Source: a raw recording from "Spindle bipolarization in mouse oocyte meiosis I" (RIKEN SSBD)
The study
Oocytes build their spindle without centrosomes. The authors film mouse oocytes to ask what part kinetochores, and the kinetochore protein Ndc80, play in giving the spindle two poles.

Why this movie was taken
It is one recording from a set of live oocytes overexpressing Cyclin B2. This one is Ndc80f/f with no Cre listed, so Ndc80 should be intact; the set also has Ndc80f/f Zp3-Cre oocytes, in which Ndc80 is deleted. The record does not say why Cyclin B2 was added. Left panel: EGFP-Map4 (microtubules, green) and H2B-mCherry (chromosomes, magenta), a confocal maximum projection of 11 planes 4 µm apart, so depth is lost. Right panel: transmitted light, middle plane only. Field 53 µm, 0.119 µm per pixel. 149 frames, about 5.06 min apart, 0 to 749 min from the start of the recording; the stage at the first frame is not recorded. 27 frames are missing and black. Jumps of the whole field are probably the microscope re-centring. Images are smoothed, with gamma 0.8 and one fixed contrast per channel; bleaching is uncorrected.

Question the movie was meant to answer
In an oocyte overexpressing Cyclin B2 with Ndc80 intact, how do the microtubules and chromosomes become arranged over time, for comparison with oocytes lacking Ndc80?

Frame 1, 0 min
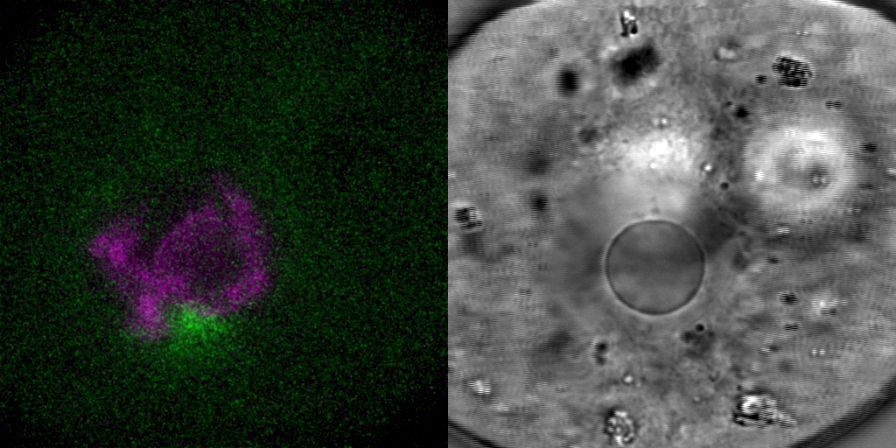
A fully grown mouse oocyte must turn its nucleus, the germinal vesicle, into a bipolar meiosis I spindle without centrosomes. Cdk1-cyclin B normally drives nuclear envelope breakdown and chromosome condensation. Acentriolar microtubule-organizing centres (MTOCs) and chromatin then nucleate microtubules, which motors and crosslinkers sort into two poles. Ndc80, in the outer kinetochore, binds microtubule ends, and in other mouse oocyte work it also recruits the antiparallel crosslinker Prc1, which promotes bipolarity. Earlier work also found that Ndc80 (Hec1) stabilizes cyclin B2. The extra Cyclin B2 is therefore probably there to separate that role from Ndc80's work at kinetochores, with this Ndc80-intact oocyte as the reference.

The oocyte is at or very near germinal vesicle breakdown, before any spindle exists. Its nucleolus is still a smooth, intact sphere about 12 µm wide. H2B-marked chromatin wraps it as a rim, with further clumps to one side, the surrounded-nucleolus arrangement typical of oocytes competent to resume meiosis; individual bivalents are not resolved. EGFP-Map4 marks one diffuse microtubule focus against the chromatin, probably a perinuclear MTOC, while the rest of the cytoplasm holds only a dim haze. I cannot trace a nuclear envelope in the transmitted-light plane, so whether it has already opened is uncertain.

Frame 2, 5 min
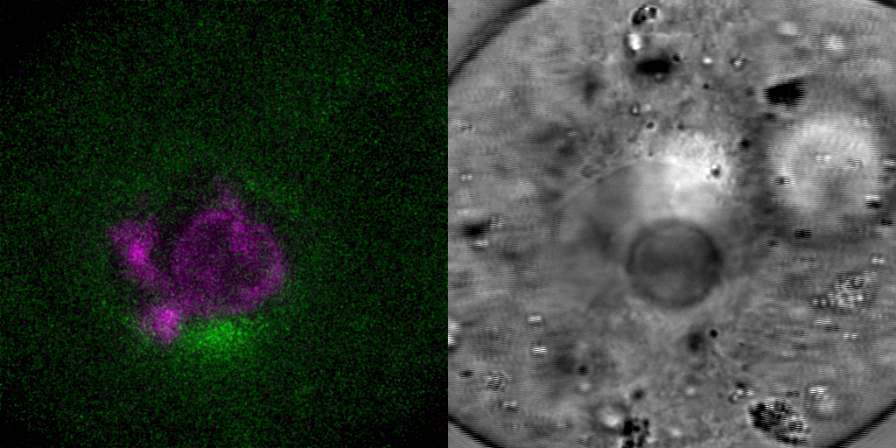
The oocyte is still at the edge of nuclear envelope breakdown, with its chromatin probably beginning to condense. The H2B-marked clumps beside the nucleolus look brighter and more compact, and the rim around it is better defined, as expected if rising Cdk1-cyclin B activity is loading condensin; one interval cannot exclude a small focus change.

The nucleolus remains whole. Its edge is softer, but the surrounding granules have changed too, so a shift in plane explains this as well as early dissolution.

The first note found no envelope. Now a faint arc several micrometres from the nucleolus separates smooth nucleoplasm from granular cytoplasm, so at least part of the germinal vesicle boundary probably persists. That does not show the envelope is sealed.

The EGFP-Map4 focus stays against the same side of the chromatin and looks slightly broader, perhaps an MTOC being stretched along the nuclear surface. No spindle-like array has formed.

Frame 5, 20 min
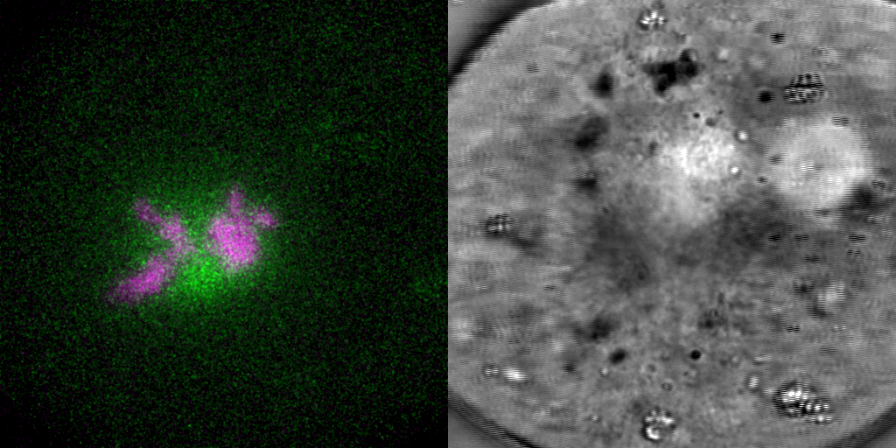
The oocyte has completed germinal vesicle breakdown within this 15 min gap, and its microtubules have multiplied in the space they now share with the chromosomes. The nucleolus and the envelope arc are both gone from the transmitted-light plane. A focus shift alone is unlikely, because the H2B rim around the nucleolus has also disappeared from the projection. Rising Cdk1-cyclin B activity, perhaps boosted by the extra Cyclin B2, probably disassembled both; without intermediate frames, their order is unknown.

The chromatin has condensed strongly. The former rim is now a compact mass roughly 6 µm wide with short projections, near the old nucleolar site, and the other clumps form thick arms. Individual bivalents remain unresolved.

The total EGFP-Map4 signal of the focus and its halo has grown four- to fivefold, spreading over about three times the area, so new microtubules have assembled rather than old ones only moving. The focus now lies in the cleft between the chromatin masses, several micrometres closer to their centre, with a weaker halo around them. MTOC-derived microtubules have probably entered the former nuclear space while the chromatin drew in around them, and Ran-GTP near chromatin may promote more assembly. No poles or spindle axis are visible.

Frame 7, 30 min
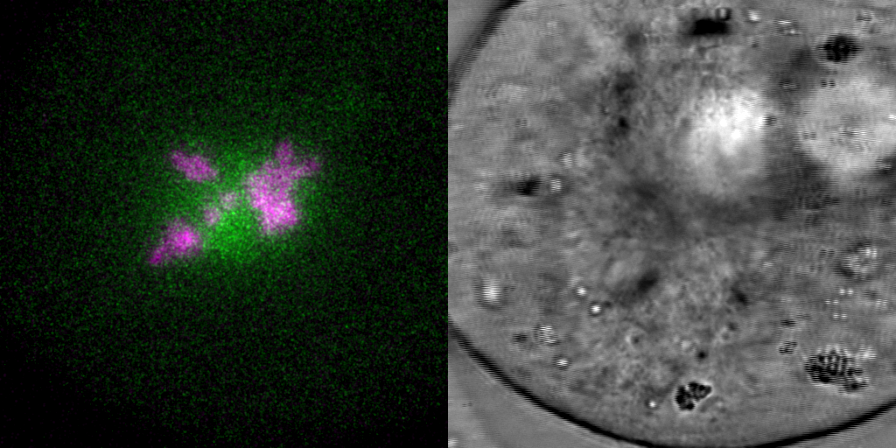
The condensing chromatin is separating into discrete bodies while microtubules spread among them. At 20 min the H2B-marked arms opposite the compact mass were nearly continuous. They became beaded by 25 min, and by 30 min they are two separate clumps with two bodies of about 1.5-2 µm between them and the large mass. These small bodies may be single bivalents, freed as condensin compacts the chromatin and loosens contacts between chromosomes; microtubule or actin forces could help pull them apart. The larger mass has elongated and become lobed, so its bivalents may be starting to separate too. Allowing for the shift of the whole field, the chromatin still spans about 22 µm, so it has not gathered.

The EGFP-Map4 focus stays in the cleft, but its peak is softer and its signal reaches further between the clumps. That fits an MTOC loosening or fragmenting, or more assembly near chromatin, though defocus could contribute. The array is one diffuse cloud, without poles, and kinetochore attachments cannot be judged.

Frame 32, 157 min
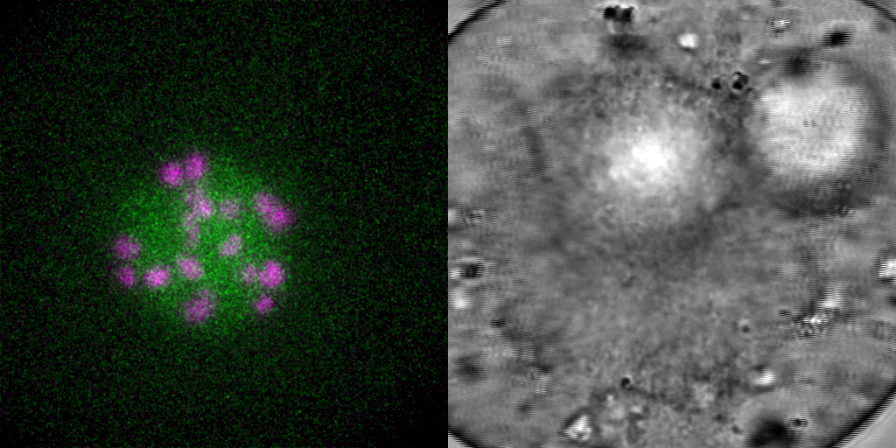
The oocyte has built an apolar microtubule ball and distributed nearly fully individualized chromosomes through or over it. By 61 min the single EGFP-Map4 focus had given way to a round array about 17 µm wide, which then grew slowly to roughly 20 µm, with no dominant centre, axis or poles. Its total EGFP-Map4 signal rose only by about a quarter since 30 min, though bleaching could hide some of the gain. Most of the change therefore looks like redistribution: the MTOC has probably fragmented and dispersed, with Ran-GTP-driven assembly near chromatin adding more slowly.

The large H2B-marked mass has resolved, supporting the earlier suggestion. About 16-18 compact bodies are visible, close to the 20 bivalents expected with some overlap. Most separated before 127 min; since then the layout has changed slowly, although one edge body has opened into two about 3 µm apart, either neighbouring bivalents parting or one turning.

The brightest bodies line the ball's edge, with dimmer ones projected inside. In other mouse oocytes, chromosomes move outward onto the ball before bipolarization, probably pushed by chromokinesins along their arms. A surface shell or an end-on belt would both fit here; lost depth prevents a choice. Having no poles about 2.4 h after envelope breakdown is not a delay, since controls elsewhere become bipolar at 3.6 ± 1.2 h [PMC8077531].

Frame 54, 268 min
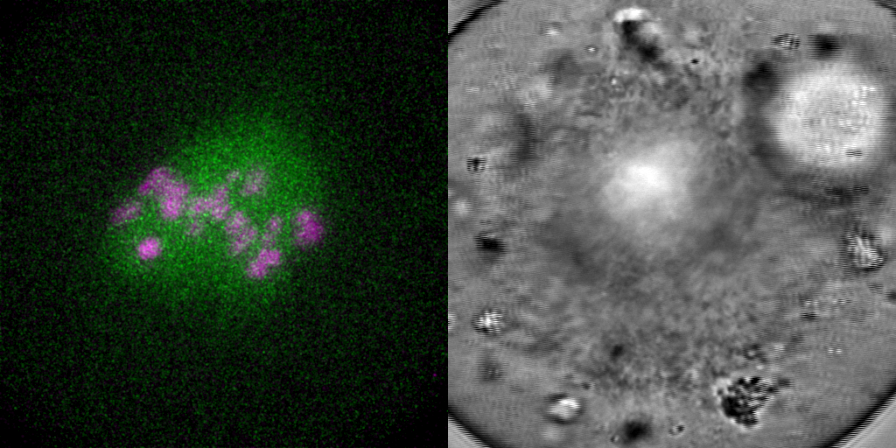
The oocyte is turning its apolar microtubule ball into an elongating, probably bipolar spindle, with the chromosomes gathering across its middle. At 157 min the H2B-marked bodies spanned roughly 20 µm in every direction. The group flattened gradually from about 200 min, EGFP-Map4 reached beyond it on one side by 238 min, and by 268 min the bodies formed an oblique band about 25 µm long and 10 µm thick, with microtubules on both faces. The array itself is now about 25 µm long and 19 µm wide. A few bodies still lie off the band, so alignment is incomplete.

Kinesin-5 sliding of antiparallel microtubules probably drives the elongation. In other mouse oocyte work, kinetochores support it through Ndc80-dependent Prc1 recruitment [PMC12214816], which this oocyte should retain; neither protein is visible here. At a little over 4 h after envelope breakdown, the timing is close to the roughly 4 h reported for bipolarization in control oocytes [PMC5797964], so extra Cyclin B2 causes no obvious delay here.

The ends are broad and one side is brighter, so poles are unfocused or the spindle is tilted. Rotation of a belt seen end-on could mimic some of this flattening, but a rotated spherical shell could not. Chromosomes overlap more, and attachments cannot be judged.

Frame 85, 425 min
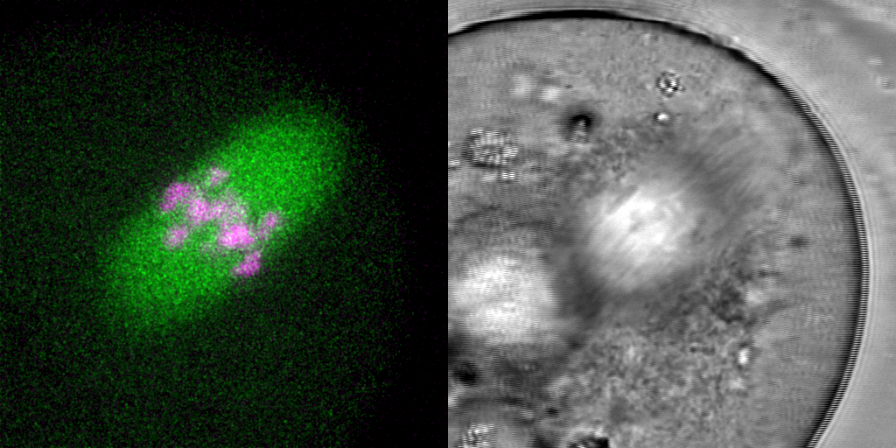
The oocyte now has a clearly bipolar spindle and has moved it off centre toward the cortex. EGFP-Map4 marks a denser barrel that lengthened from about 30 to 36 µm, counting its dim ends, and narrowed from 19 to 14 µm, mostly before 385 min; this supports the earlier bipolar reading and makes rotation alone unlikely. Antiparallel sliding probably lengthened it while crosslinkers bundled the microtubules; fine streaks run along the spindle axis in transmitted light. The ends remain blunt.

The chromosome band was thinnest near 300 min, about 21 µm long and 6-7 µm thick. By about 360 min it had drawn in to 14-15 µm across the spindle, while bodies shifted poleward on either side and thickened it slightly, perhaps from unstable attachments or a change of tilt. They do not form two separating sets, so this is not anaphase.

Migration was abrupt. Until about 370 min the spindle centre stayed within about 3 µm of the oocyte's centre; by 410-425 min it lay 11-12 µm away, roughly 0.2 µm per minute, and the leading end's gap to the cortex fell from about 7 to 3 µm after 395 min. Large refractile bodies shifted the opposite way, as displaced cytoplasm or some rolling of the oocyte would cause. In other mouse oocyte work, F-actin drives this migration with myosin II at the poles [PMC8077531], preparing a small polar body. The half facing the cortex turns brighter only as a refractile body comes to lie beside the inward half, so optical shadowing may contribute.

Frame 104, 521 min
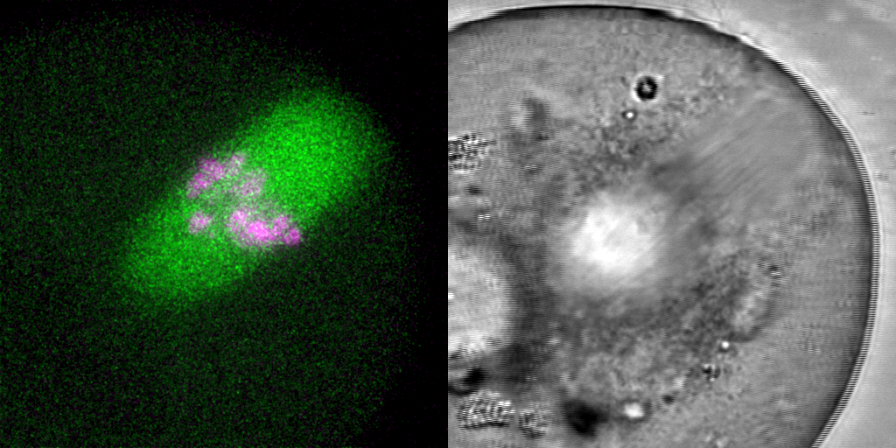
The oocyte has delivered its bipolar spindle almost to the cortex but is still holding its chromosomes across the middle, with no anaphase. Relative to the cortex, the chromosome group has advanced only about 1.5-2 µm since 425 min. The leading spindle end now nearly touches the cortex, and spindle streaks in transmitted light reach almost to it, so migration has slowed or is ending. The barrel remains roughly 35 µm long with blunt ends and denser EGFP-Map4 in the cortical half.

The chromosomes keep rearranging within a group about 14 µm across. By 516-521 min they form two main clusters around a sparser centre, with one body on the inward side. The clusters lie apart across the spindle's width, not along its axis, so they are not segregating homologues; a tilted, partly hollow chromosome ring would fit. Bivalents are probably still correcting attachments, and high Cdk1-cyclin B2 or an unsatisfied checkpoint could delay anaphase, but neither is measured here.

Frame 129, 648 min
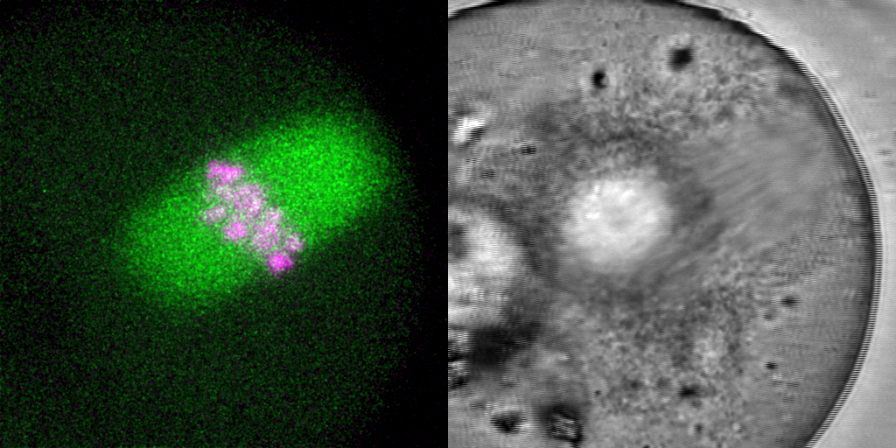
The oocyte is holding a metaphase I-like spindle at the cortex, with its chromosomes better aligned but homologues not segregating. The two H2B-marked clusters of 521 min have been replaced by a more continuous oblique plate about 13 µm long, with bodies at its formerly sparse centre. This supports the earlier view that the clusters were not segregating sets. Alignment is still dynamic: one body sat several micrometres inward of the plate at 628-633 min, then closer to the others by 648 min, probably correcting its attachment, though a change of tilt could contribute.

The EGFP-Map4 barrel remains about 35 µm long, blunt-ended and denser in the cortical half. Its axis has turned slightly, but it has come no nearer the cortex and no polar body forms, so migration has effectively stopped.

More than ten hours after envelope breakdown, this is late in the usual range for anaphase I in mouse oocytes. Excess Cyclin B2 could keep Cdk1 active and separase inhibited; persistent checkpoint signalling is the alternative.

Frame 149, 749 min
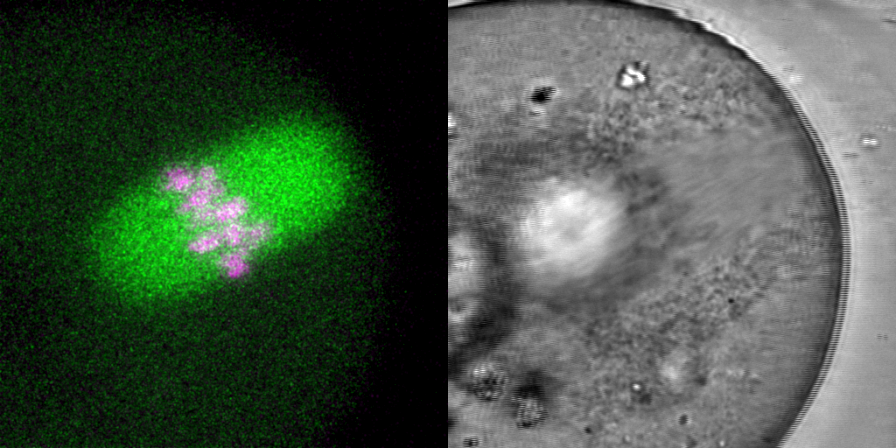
The oocyte is still held in metaphase I about 12 hours after envelope breakdown, with its homologues together and no polar body. Mouse meiosis I usually takes 8-12 h [PMC5797964], so this oocyte is at or past the end of the normal range; a delay is likely, but a lasting arrest is not shown. The bipolar EGFP-Map4 barrel remains roughly 35 µm long and blunt-ended, a few micrometres short of the cortex, so neither migration nor elongation has resumed.

The chromosome plate has kept its length but is not static: at 713 min one body sat about 3 µm inward of it, and by 749 min the bodies were closer together again. Several H2B-marked bodies now lie stretched along the spindle axis, as expected if bivalents are bioriented and their kinetochores are pulled toward opposite poles.

That weakens gross attachment failure as the cause of the delay, although the excursion leaves room for a few faulty attachments signalling to the checkpoint. Excess Cyclin B2 sustaining Cdk1 activity is the other candidate: non-degradable cyclin B2 arrests mouse oocytes at metaphase I [PMC7993350], but normal cyclin B2 is destroyed late in meiosis I [PMC3659288], and which form was expressed here is not recorded. Light damage also remains possible. As a reference, this Ndc80-intact oocyte passed from ball to bipolar spindle and aligned its chromosomes despite the extra Cyclin B2.

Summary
Mouse oocytes build the meiosis I spindle without centrosomes: MTOCs and chromatin supply microtubules, which motors and crosslinkers sort into two poles. At 0 min this oocyte's chromatin still surrounded an intact nucleolus beside one EGFP-Map4 focus. By 20 min the nucleolus and the visible envelope arc were gone, the chromatin had condensed and the microtubule signal had grown four- to fivefold, probably driven by Cdk1-cyclin B. Chromosomes separated into discrete bodies from 30 min. A round, poleless microtubule ball was present by 61 min and reached roughly 20 µm by 157 min, with about 16-18 bodies on or in it. From about 200 min the chromosomes flattened gradually into a band, and by 268 min the ball was elongating across it. The spindle became a barrel about 35 µm long, most of it by 385 min, and between about 370 and 425 min it moved some 9 µm off centre; migration had nearly stopped by 521 min. The chromosomes kept rearranging, formed a more continuous plate by 648 min, and were still largely aligned at 749 min apart from brief excursions. No anaphase or polar body appeared.

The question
In this oocyte, microtubules went from one focus (0-20 min), through an apolar ball (61-157 min), to an elongating array (268 min) and a blunt-ended bipolar barrel (425-749 min). Chromosomes went from clumps, to individual bodies spread over the ball, to a loose band, then a compact, still shifting plate. Bipolarization therefore occurred with extra Cyclin B2 and Ndc80 intact, at about the time reported for control oocytes. One Ndc80-deleted oocyte from the same set, also overexpressing Cyclin B2, differs sharply: after envelope breakdown its chromosomes scattered widely, its microtubules stayed a diffuse or irregular array without a clean bipolar barrel, and no aligned plate formed by 754 min. The pair fits a role for Ndc80 that extra Cyclin B2 does not replace, but it is one oocyte each, protein levels are unmeasured, and there is no control lacking extra Cyclin B2. The flattened projection leaves kinetochore attachments and the exact onset of bipolarity uncertain.

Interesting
1. The oocyte held aligned, apparently stretched bivalents about 12 hours after envelope breakdown, at or past the end of the usual 8-12 h of mouse meiosis I [PMC5797964]. Excess Cyclin B2 may sustain Cdk1 activity, although the published metaphase I arrest used a non-degradable form [PMC7993350]; checkpoint signalling or light damage could also delay anaphase. A delay is likely, its cause is open. Test with securin and Cdk1 reporters, an Mps1 inhibitor, and oocytes without added Cyclin B2.

2. The two spindle halves were not equally bright in EGFP-Map4. One side led while the ball elongated, the halves were nearly equal from about 320 to 405 min, and the cortical half was then 20-40% brighter to the end. The poles may hold unequal MTOC material, but the late difference appeared just as a large refractile body came to lie beside the inward half, and tilt or depth could also mimic it. Confidence is low. Test with fine three-dimensional imaging of tubulin and pericentrin.

3. Total EGFP-Map4 signal in the array rose almost continuously after envelope breakdown, about threefold between 20-40 min and 690 min, despite uncorrected bleaching, then levelled off. Until about 500 min the surrounding cytoplasm stayed nearly constant, which favours continued microtubule assembly or bundling; after that the cytoplasm brightened too, so accumulating reporter probably contributes. The rise is sure, its meaning is not. Test with endogenous tubulin staining over time.

